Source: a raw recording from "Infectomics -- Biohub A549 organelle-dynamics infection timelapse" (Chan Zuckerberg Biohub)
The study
The archive films live A549 human lung adenocarcinoma cells carrying fluorescent reporters on a combined label-free and light-sheet microscope, with and without flavivirus infection, to follow organelles and infection over time. With this marker it filmed Zika virus at MOI 5 (30 fields, five wells) and an uninfected control (6 fields, well D6).

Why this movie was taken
It is one uninfected control field (no virus or vehicle), for comparison with the Zika wells; it was not chosen for what it shows and may be uneventful. Left: fluorescence, green = G3BP1 (cytosolic; gathers in stress granules), magenta = pAL17 (viral infection reporter; from general knowledge, such sensors are anchored in the ER and enter the nucleus once cut by the viral protease). Right: label-free phase, same field, one plane. 55 frames, 30 min apart, 3 to 30 h after the other wells were infected (archive's clock taken as the first frame); 0.227 µm per pixel. Fluorescence is a projection that may miss part of the cell depth, gamma 0.7, fixed contrast; bright parts can saturate. No bleaching, drift or focus correction. Fields of this well may overlap.

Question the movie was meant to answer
Without virus, how do the distribution and brightness of G3BP1 and the reporter, and the cells' shape and number, behave over 27 h?

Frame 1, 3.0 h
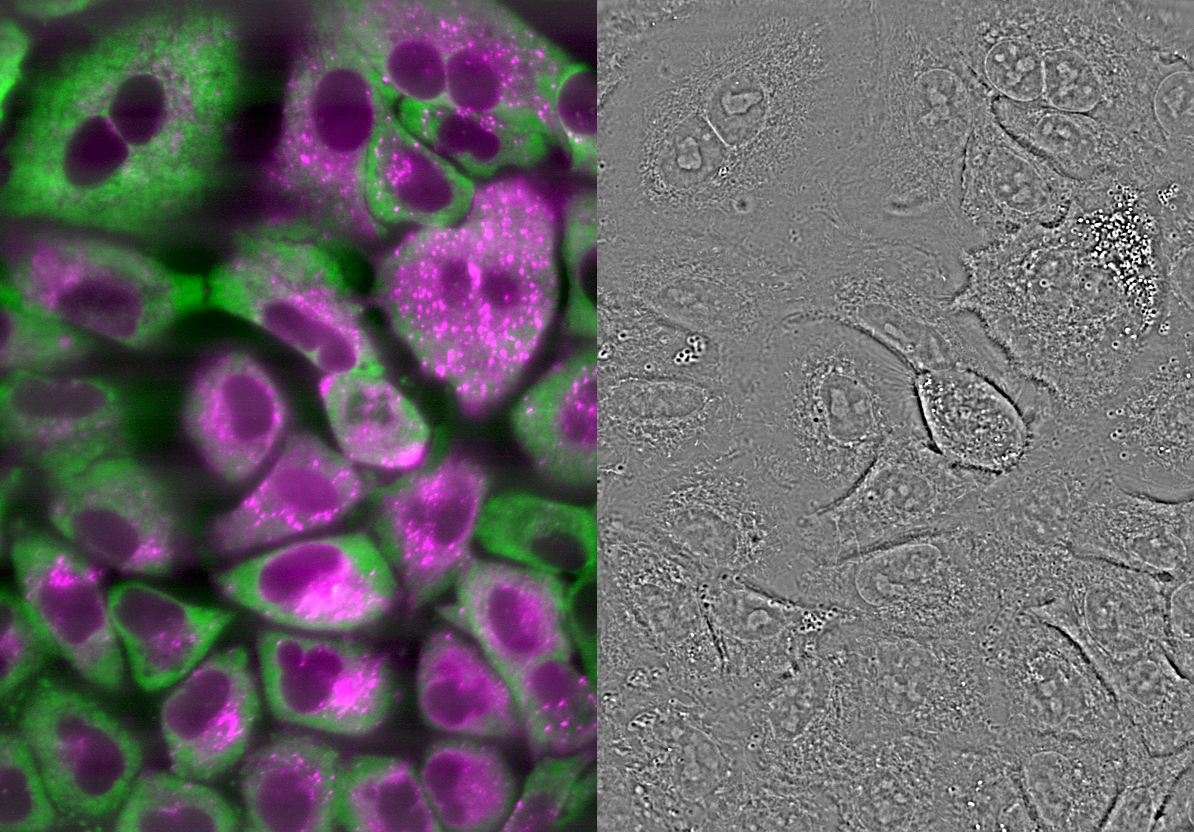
These A549 cells form an epithelial-like sheet of lung carcinoma cells that spread, migrate and divide in culture. G3BP1 is an RNA-binding protein that normally stays dispersed in the cytosol; when stress stalls translation, it helps condense untranslated mRNAs into stress granules. The pAL17 reporter is probably held at the ER until a viral protease releases it to the nucleus. With no virus here, the field tests how far both markers and the cells drift by themselves over 27 h.

The cells look unstressed at the start: G3BP1 is smooth through the cytoplasm and largely excluded from nuclei, with no clear granules. The reporter varies widely between cells, gathering beside the nucleus or in scattered puncta, possibly Golgi, endolysosomes or aggregates. Nuclei already carry a weak, even reporter signal, so faint nuclear signal alone cannot indicate infection.

Ploidy and size also differ. Several cells hold two nuclei, including a very large, puncta-filled one, suggesting past failed cytokinesis. Near the centre, one compact cell has a strong phase edge and no clear nuclear outline, with G3BP1 reaching into its mottled middle. It has probably entered mitosis and lost its nuclear envelope, although early death is possible; later frames should tell.

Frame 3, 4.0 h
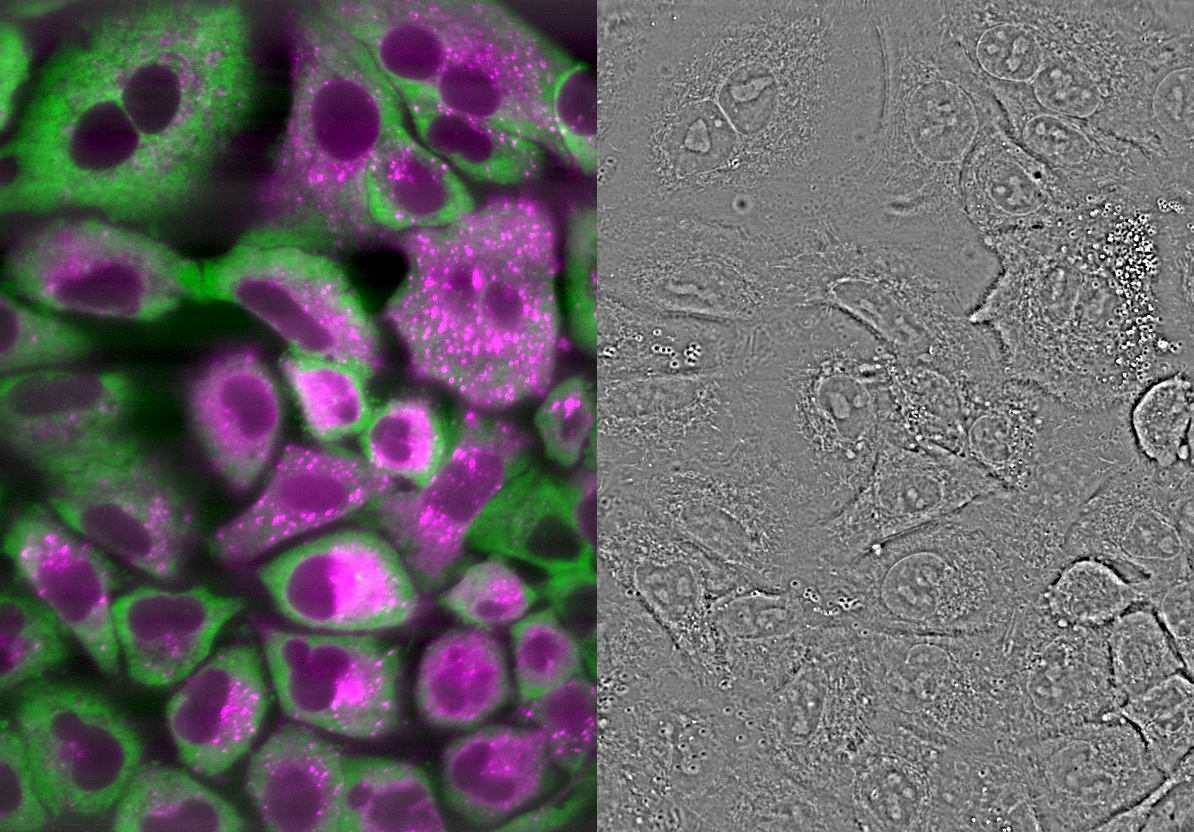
The compact central cell was in mitosis, which settles the earlier uncertainty between division and death. By 3.5 h it had split into two blebbing daughters, and by 4.0 h each has flattened and rebuilt a nucleus that excludes G3BP1 again. In other dividing cells such blebs release cortical pressure during cytokinesis, so here they are not a sign of apoptosis.

A neighbour toward the lower right went through this even faster: it was in interphase at 3.0 h, rounded with G3BP1 in its former nuclear region and a probable metaphase band in phase at 3.5 h, and is apparently two small cells by 4.0 h. Another cell at the right edge has rounded and may also be dividing.

The reporter now concentrates brightly around the central daughters' nuclei, not inside them, probably as ER and Golgi regather in small, thick cells. Cleavage is not needed to explain this. G3BP1 still forms no clear granules, and the large binucleate cells stay intact.

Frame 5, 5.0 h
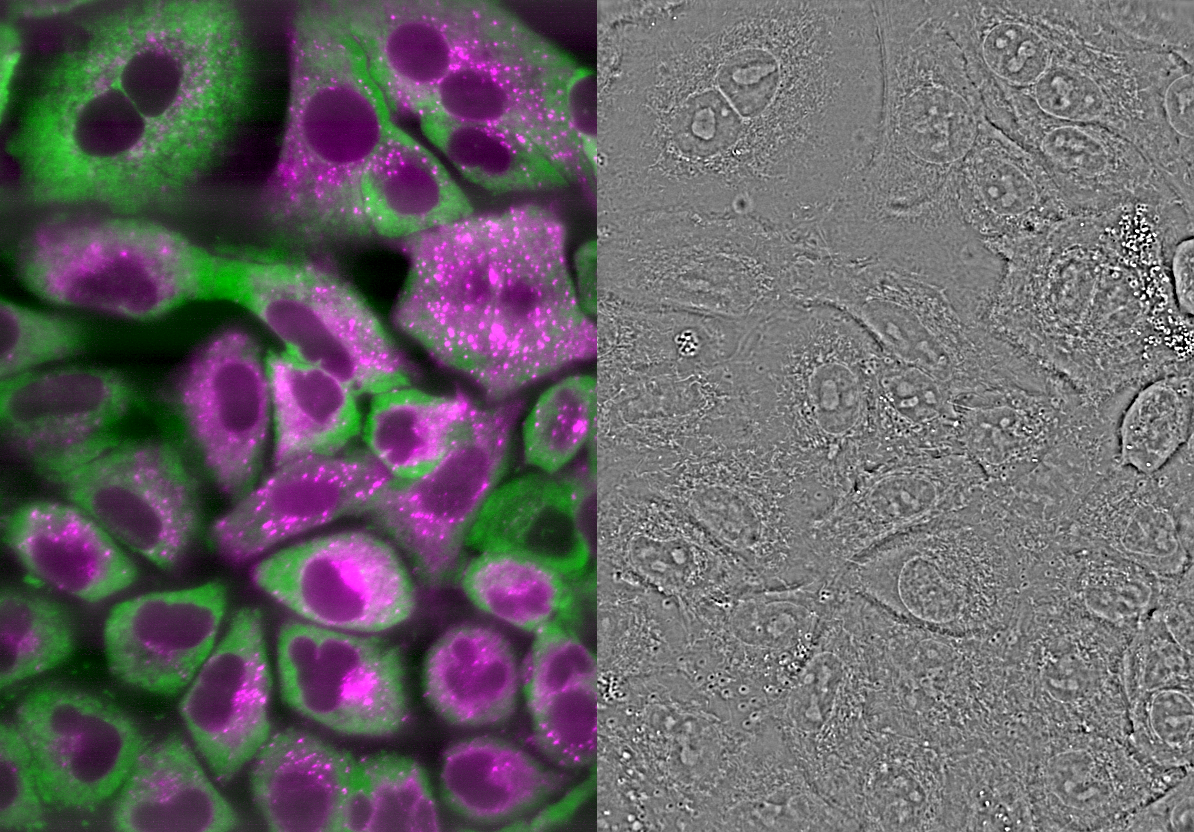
The newborn cells are leaving mitosis and settling into early G1, re-spreading and rebuilding an interphase layout. The two central daughters lose their rounded shape, flatten into angular cells wedged among their neighbours, and show nucleoli in phase, which suggests that ribosome production is restarting. Their nuclei are larger but still lobed, probably because they are still expanding and are indented by the organelles beside them. The small cell to the lower right spreads in step.

As the central daughters spread, their reporter goes from near-saturated to a paler perinuclear zone, with no matching nuclear rise. That supports the earlier reading that thickness and crowded membranes, rather than cleavage, made it bright.

The cell that rounded at the right edge has a nucleus again by 4.5 h and re-spreads as a much smaller cell than the broad one it replaced. It is probably one daughter of a division completed around 4.0 h, with its sister outside the field. G3BP1 remains diffuse, even after mitosis, and the large binucleate cells persist.

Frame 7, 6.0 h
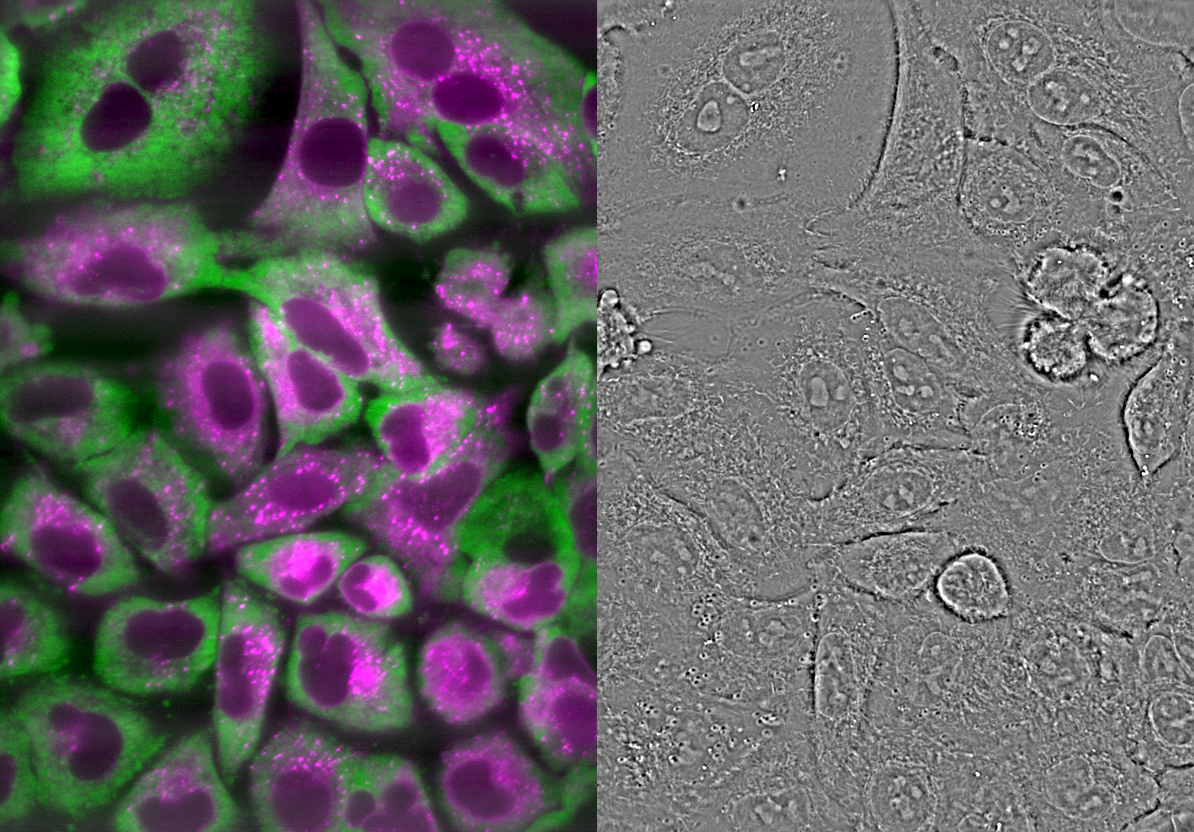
The very large, puncta-filled binucleate cell has apparently entered mitosis and is dividing three ways. At 5.0 h its two nuclei were already faint. By 5.5 h it had retracted behind a strong phase edge and G3BP1 reached its middle, so the nuclear envelopes had probably broken down. By 6.0 h deep furrows carve it into three rounded lobes. A cell that once failed cytokinesis often carries extra centrosomes, which can build a multipolar spindle and leave unevenly shared chromosomes. Apoptotic break-up is less likely but remains possible until nuclei reform.

Below the centre, a mononucleate cell makes an ordinary division in the same hour. It rounds up around a metaphase plate, with the reporter pushed to the flanks, probably because spindle and chromosomes exclude membranes. It then gives two daughters with nuclei and bright perinuclear reporter, one already spreading while the other stays round.

A cell at the left edge is blebbing, but its fate is unclear. G3BP1 forms no clear granules, even through these divisions.

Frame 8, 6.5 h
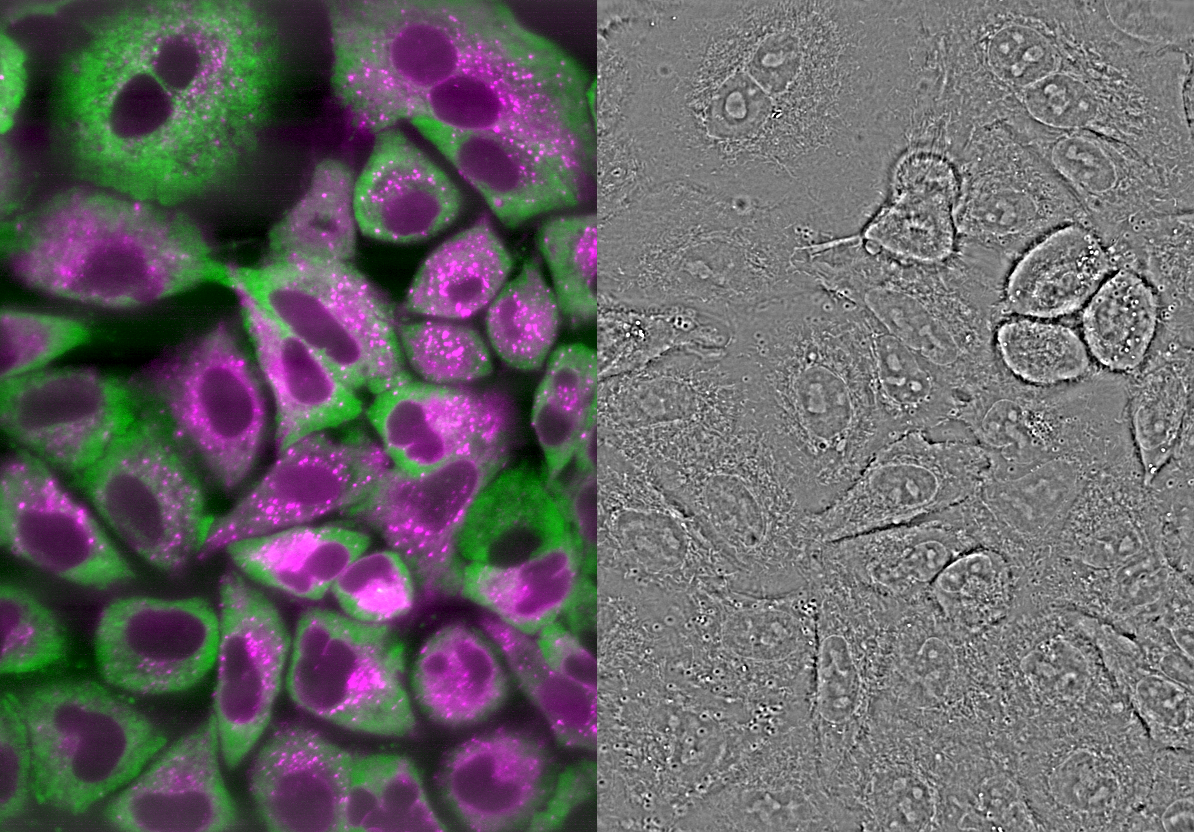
The three-way division is holding as three lobes, which weakens the earlier alternative of apoptotic break-up. The lobes have smoothed, broadened and pressed together along distinct boundaries, although cytoplasmic bridges between them could not be seen and are not excluded. The upper lobe shows a small zone that excludes the reporter, probably a reforming nucleus, and the right one a less distinct one. In the lower-left lobe puncta obscure any nucleus, so whether it received a full share of chromosomes remains open.

Just to their left, a tall, spread cell with a large round nucleus has gone through mitotic entry and is apparently already cleaving, all within this half hour. It has pulled in, leaving a retraction fibre, and its nucleus has given way to a small, irregular zone poor in both markers, probably condensed chromosomes. Phase shows a waist between two rounded lobes, which fits anaphase or early furrowing.

The blebbing cell at the left edge has flattened and sent out a protrusion, arguing against death. Below the centre, the rounder daughter is spreading, with its perinuclear reporter still bright. G3BP1 remains diffuse.

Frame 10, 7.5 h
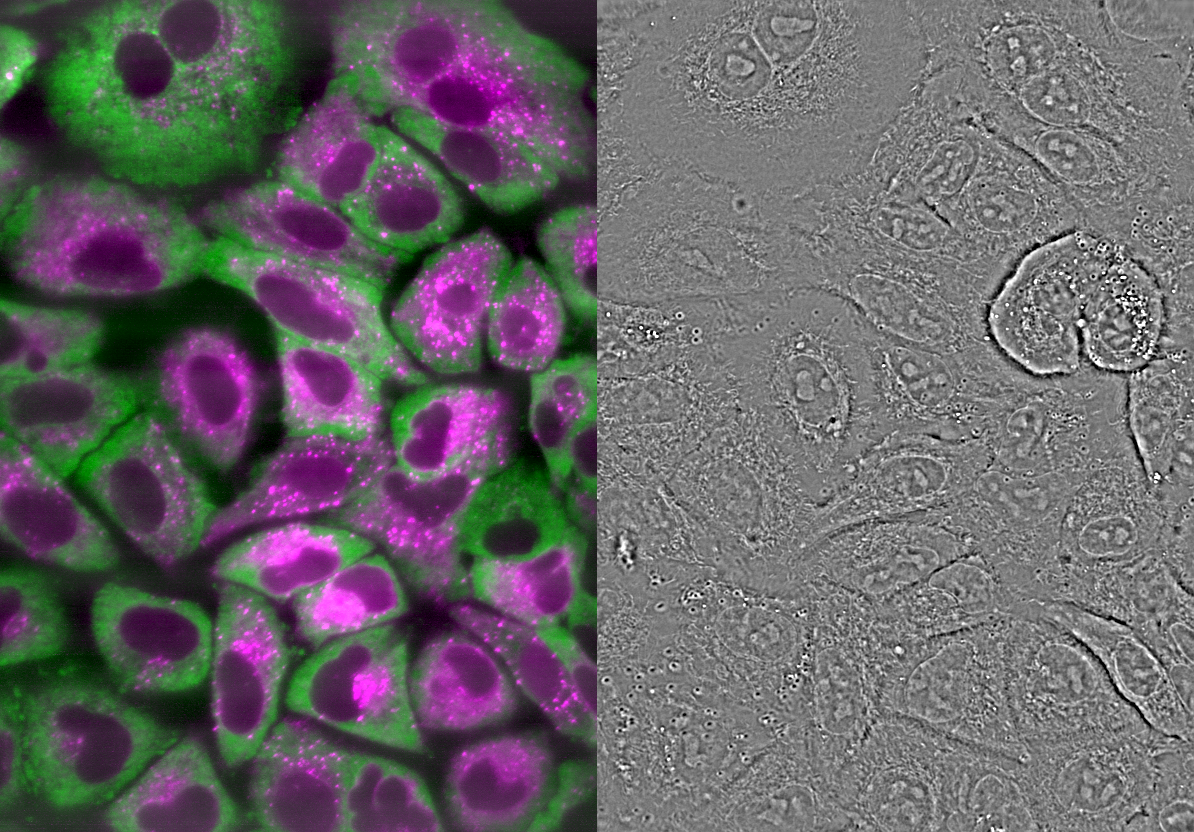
The three-way division is partly failing. At 7.0 h three lobes were still distinct, but by 7.5 h the boundary between the upper and lower-left lobes is gone and they form one broad cell, next to a right-hand lobe that keeps its boundary. That furrow probably regressed before abscission, perhaps because the midzone between those two poles was too weak to hold it; fusion of finished daughters is less likely. The merged cell shows one clear nucleus-like zone, so whether it inherited a second is unresolved. This route would help maintain the large, multinucleate cells here.

The neighbouring mitotic cell divided normally: two daughters with nuclei by 7.0 h, flattened with nucleoli by 7.5 h. That speed fits the waisted outline it already had at 6.5 h, when it was probably in anaphase or furrowing.

Below the centre, both newer daughters have spread, still with bright perinuclear reporter. G3BP1 remains diffuse, even in the cell with failed cytokinesis.

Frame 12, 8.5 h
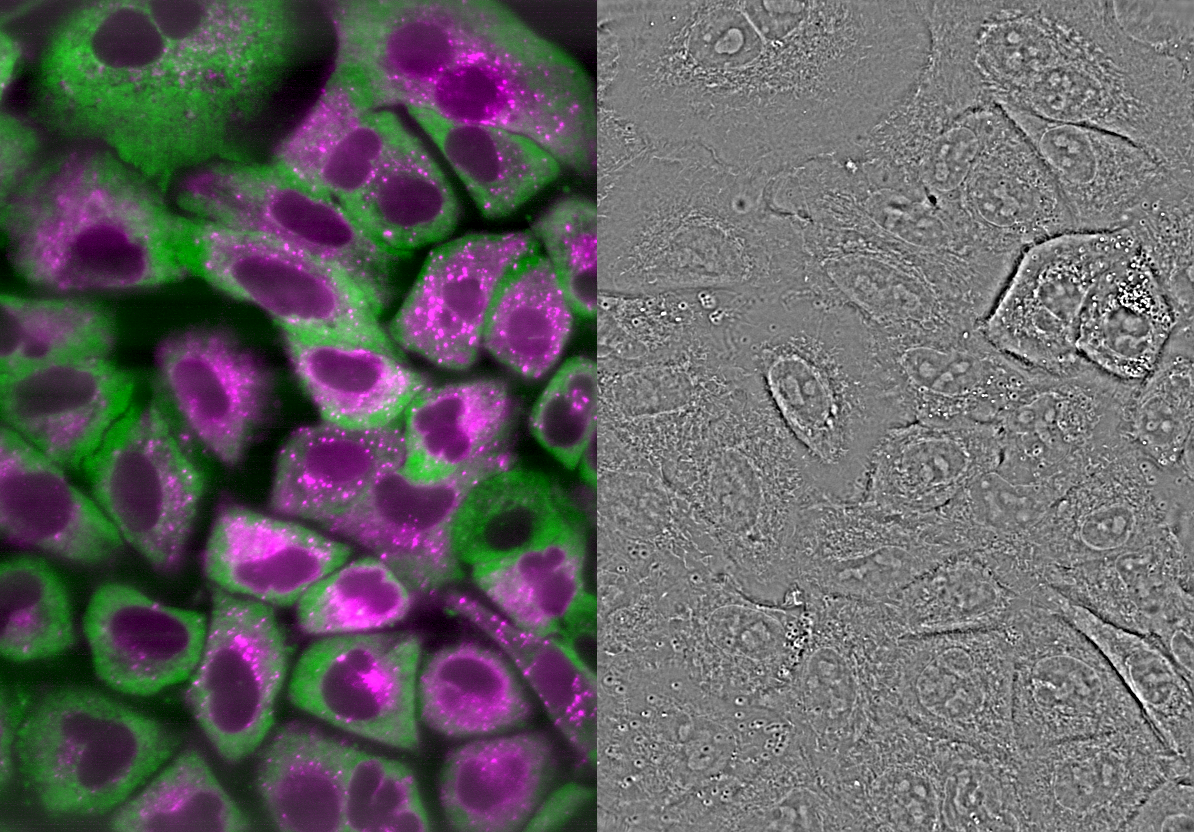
The cells born earlier are settling into the sheet, and no new division is visible in this interval. The products of the failed three-way division stay two cells, supporting a furrow that regressed for good. Both become angular and press flat against each other, but keep strong phase edges, so they probably remain thick two hours after cleavage, while ordinary daughters here flattened within about one. The merged cell has a distinct nucleus and, by 8.5 h, a smaller reporter-poor patch beside it. This could be a second small nucleus or a lobe, but also a vacuole.

Below the centre, the two daughters pull apart slightly and become polygonal, with reporter still concentrated beside enlarging, lobed nuclei.

Just above them, an elongated cell withdraws its long tail and becomes compact, as migrating cells do when rear adhesions release and actomyosin contracts. In the upper part of the sheet, a gap opens between neighbours, consistent with loose junctions. G3BP1 remains diffuse throughout these changes, without clear granules.

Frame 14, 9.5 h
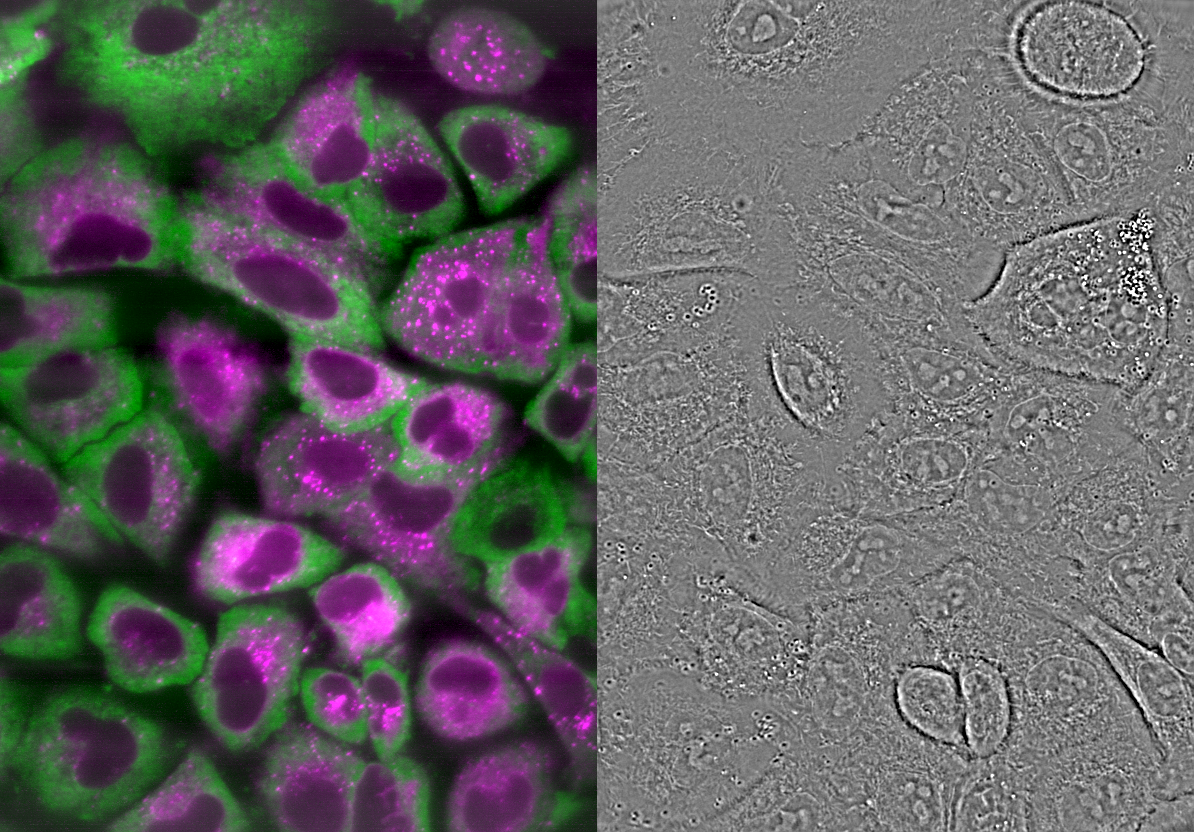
The three-way division has now failed completely. Its two remaining products kept a boundary at 9.0 h, but by 9.5 h they form one broad, spread cell with two clear nuclear zones and a smaller one beside the left-hand zone. They were probably still joined by a cytoplasmic bridge that widened as the last furrow regressed, so the cell likely keeps its replicated genome undivided.

At the upper right, another large binucleate cell is entering mitosis. It retracts and loses clear nuclear outlines at 9.0 h, then rounds up with fine retraction fibres and puncta throughout. Whether it divides in two or more is open.

Near the bottom, a mononucleate cell divides normally. Its juxtanuclear reporter cluster becomes two patches flanking the chromosome zone, and each daughter receives one, consistent with Golgi-like membranes partitioned by the spindle.

Left of centre, the reporter blurs over one cell's nucleus while nucleoli persist. Overlying membrane or changed focus probably explains it. G3BP1 stays diffuse.

